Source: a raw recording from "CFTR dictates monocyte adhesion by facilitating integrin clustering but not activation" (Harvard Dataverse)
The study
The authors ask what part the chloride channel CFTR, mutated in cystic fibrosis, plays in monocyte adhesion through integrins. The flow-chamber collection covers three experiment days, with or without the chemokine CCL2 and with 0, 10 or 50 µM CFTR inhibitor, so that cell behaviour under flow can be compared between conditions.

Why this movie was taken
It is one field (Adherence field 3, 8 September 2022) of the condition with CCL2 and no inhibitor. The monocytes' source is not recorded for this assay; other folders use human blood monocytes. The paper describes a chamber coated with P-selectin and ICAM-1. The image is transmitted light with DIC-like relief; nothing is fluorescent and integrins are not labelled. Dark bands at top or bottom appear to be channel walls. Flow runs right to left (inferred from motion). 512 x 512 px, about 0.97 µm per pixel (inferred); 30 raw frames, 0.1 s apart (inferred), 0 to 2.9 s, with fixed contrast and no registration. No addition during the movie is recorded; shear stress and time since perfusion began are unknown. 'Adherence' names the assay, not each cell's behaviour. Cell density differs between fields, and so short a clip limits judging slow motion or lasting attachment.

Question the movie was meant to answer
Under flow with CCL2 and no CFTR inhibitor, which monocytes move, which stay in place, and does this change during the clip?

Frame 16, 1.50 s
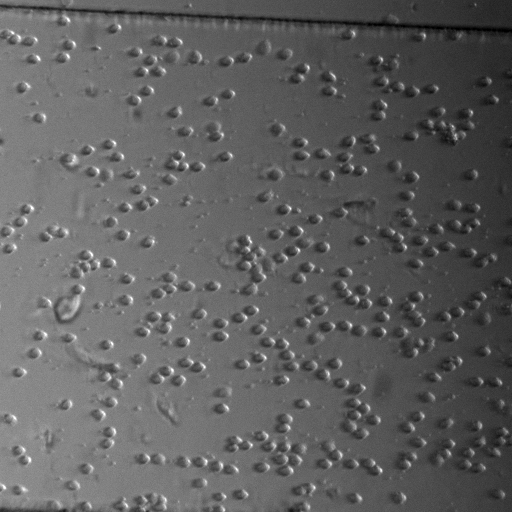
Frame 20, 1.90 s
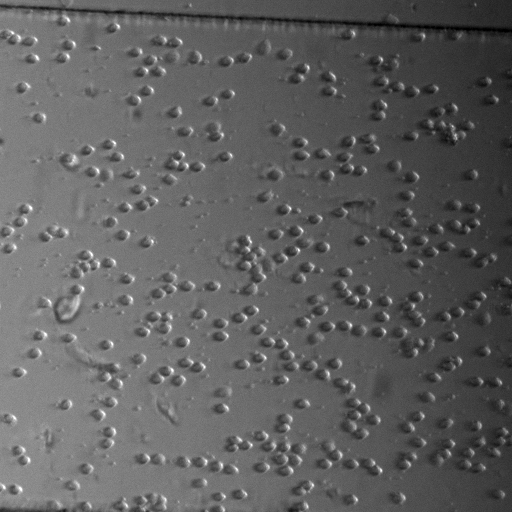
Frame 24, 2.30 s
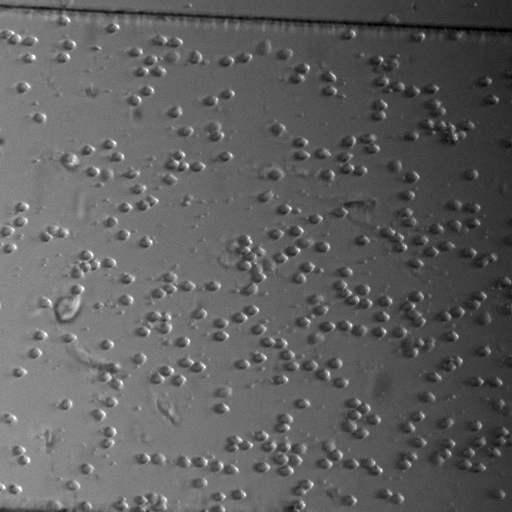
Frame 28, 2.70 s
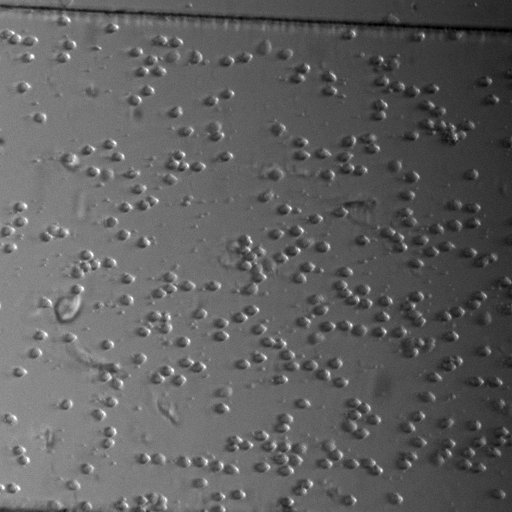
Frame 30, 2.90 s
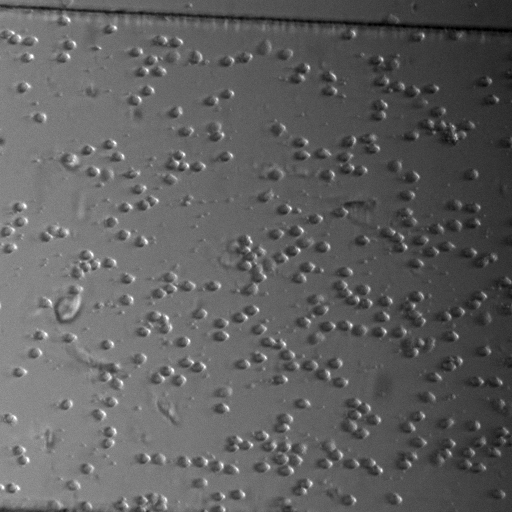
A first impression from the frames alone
Released cells act as an internal shear gauge, and the shear may be high. The notes report streaks over 200 µm long starting at the sites where held cells vanished. If frames are 0.1 s apart, those cells moved at about 2 mm/s or more almost at once. A free 10 µm cell very near a wall moves at roughly half the shear rate times its radius. A cell that stayed near the floor would therefore imply a wall shear rate of several hundred per second or more, a stress of several dyn/cm2 in a water-like medium. Round, unspread cells holding for 3 s at such a load would be a stronger adhesion result than the untimed, unknown-shear record suggests. Lift-off into faster streamlines or a wrong frame interval would change the estimate.

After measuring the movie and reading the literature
Released cells streak downstream as fast as expected
White blood cells that let go of the chamber floor smear into streaks roughly 200 µm long in a single frame, a speed compatible with the ordinary flow used in this type of assay and no sign in itself of an unusually strong grip.

Most monocytes in this field stay put: of 154 cells matched between first and last frames, 10 moved 2 pixels or more downstream (cells that left are not among the matches). I traced four that let go, and all four became thin lines starting where the cell had sat. Three cover about 195 pixels or more in a frame; the fourth goes in the last frame and shows about 100.

The lines are real. They follow the channel wall, and the same filter finds none across it in this movie. No frames repeat and the field shifts by at most 0.3 pixel. Neighbour subtraction makes them visible but cannot make oblique lines that continue into the next frame; the streak shape itself is motion blur within an exposure. At the inferred scale and rate they mean about 1.5 to over 3 mm/s. The reader's 'about 2 mm/s' holds; the start at frame 19 does not, since slower lines occur in frames 6-7.

The flow behind them is inferred, not measured. Timestamps, exposure, pump settings and channel height are missing, and no beads were run. The pixel scale cancels, because displacement and cell radius share pixels. The one release with both streak ends in view gives 560-860 /s, or 4-9 dyn/cm2, if it skims the floor. But speeds differ at least twofold, and a cell one radius higher needs only a quarter to a third of that shear. A focus test did not settle this: nine streaks were 3-5 pixels wide, as expected for in-focus cells, but traced blank frames give similar widths and focal depth is unknown. Released cells therefore give an order of magnitude.

Nothing shown makes the holding remarkable. An earlier P-selectin/ICAM-1 study applied 6 dyn/cm2 and saw leukocytes arrest, a value inside the estimate. Streak length over exposure time is an established shear gauge, used with beads in a P-selectin chamber. Fast streaks, though not traced releases, occur in 5 of 5 other movies, with or without CCL2 and with 50 µM inhibitor; in one, no-CCL2 field 6, the count is weak (two against one false positive), and across-flow nulls gave one false positive in another. This fits a property of the flow, but I did not compare release rates between treatments.

The record states no shear, and the source paper could not be opened, so it may give the value. I put routine flow of a few to about 10 dyn/cm2 at 75%, weaker flow with lifted cells at 18%, and unusually high shear at 4%.

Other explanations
(1) Lift-off into faster streamlines, so shear is only 1-3 dyn/cm2: the same displacements at a centre height of two radii need about 140-290 /s. For: twofold speed spread on a crowded floor. Against: full speed within 1-2 frames; streak width shows no defocus (weak). Likely for the fastest streaks; as the account of all, 18%.
(2) Wrong frame interval: no timestamps; shear scales inversely. Not testable; about 10% for a serious error, overlapping the others.
(3) Unusually high shear (>12 dyn/cm2): needs the fastest streaks at the floor and the slower ones (155, 195, 207 px) held back by neighbours or the side wall. Floor-level estimates for those three stay at or below 9.1 dyn/cm2. 4%.
(4) Camera, compression, registration or subtraction artefact: wall-parallel direction, empty nulls in the main movie, frame-to-frame continuity and vacated sites exclude it; <1%.
(5) Flow surge in mid-clip: streaks are commoner after frame 18 and the field shifts by <=0.3 px from about frame 15; chance arrivals explain it equally. Cannot tell.

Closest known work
Nearest: PMC4928115 (opened in passages): P-selectin rolling chamber whose wall shear was calibrated by bead streak length divided by exposure time. Same gauge; it has 500 nm beads and known geometry at the channel axis, where here the tracers are released cells at unknown height. Left as new: only that released leukocytes serve as a rough version, which is a lesser method.
PMC5013657 (opened in passages): neutrophils on P-selectin/ICAM-1/IL-8 arresting at 6 dyn/cm2 in a ~29 x 300 µm channel and counted after a 5-min wash. Shows leukocytes holding at several dyn/cm2 is routine; differs in cell type and chemokine, and does not infer shear from released cells.
PMC5434452 (abstract only): monocytes on collagen under shear. PMC3281875 (abstract only): velocimetry around adherent leukocytes. Goldman near-wall theory is used from established knowledge, not opened.

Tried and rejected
Fixed line slopes (0, ±0.05) found no streaks in the 50 µM movie; using that channel's tilt recovered them, so the zero was no true absence. A first detector run returned nothing and was simplified. Automatic box fits of streak ends failed where held cells crossed the path or streaks left the image (frames 18, 20, 24 and field-8 rows). Automatic cell sizes ran from 6 to 15 px with threshold; outlines of about 11 px across flow and 14 along it were used, and the shear range carries this error. Streak width as a height test came out consistent with floor level but weak, since traced blank frames give similar widths. Literature searches for released-cell speed as a gauge found only the bead calibration.

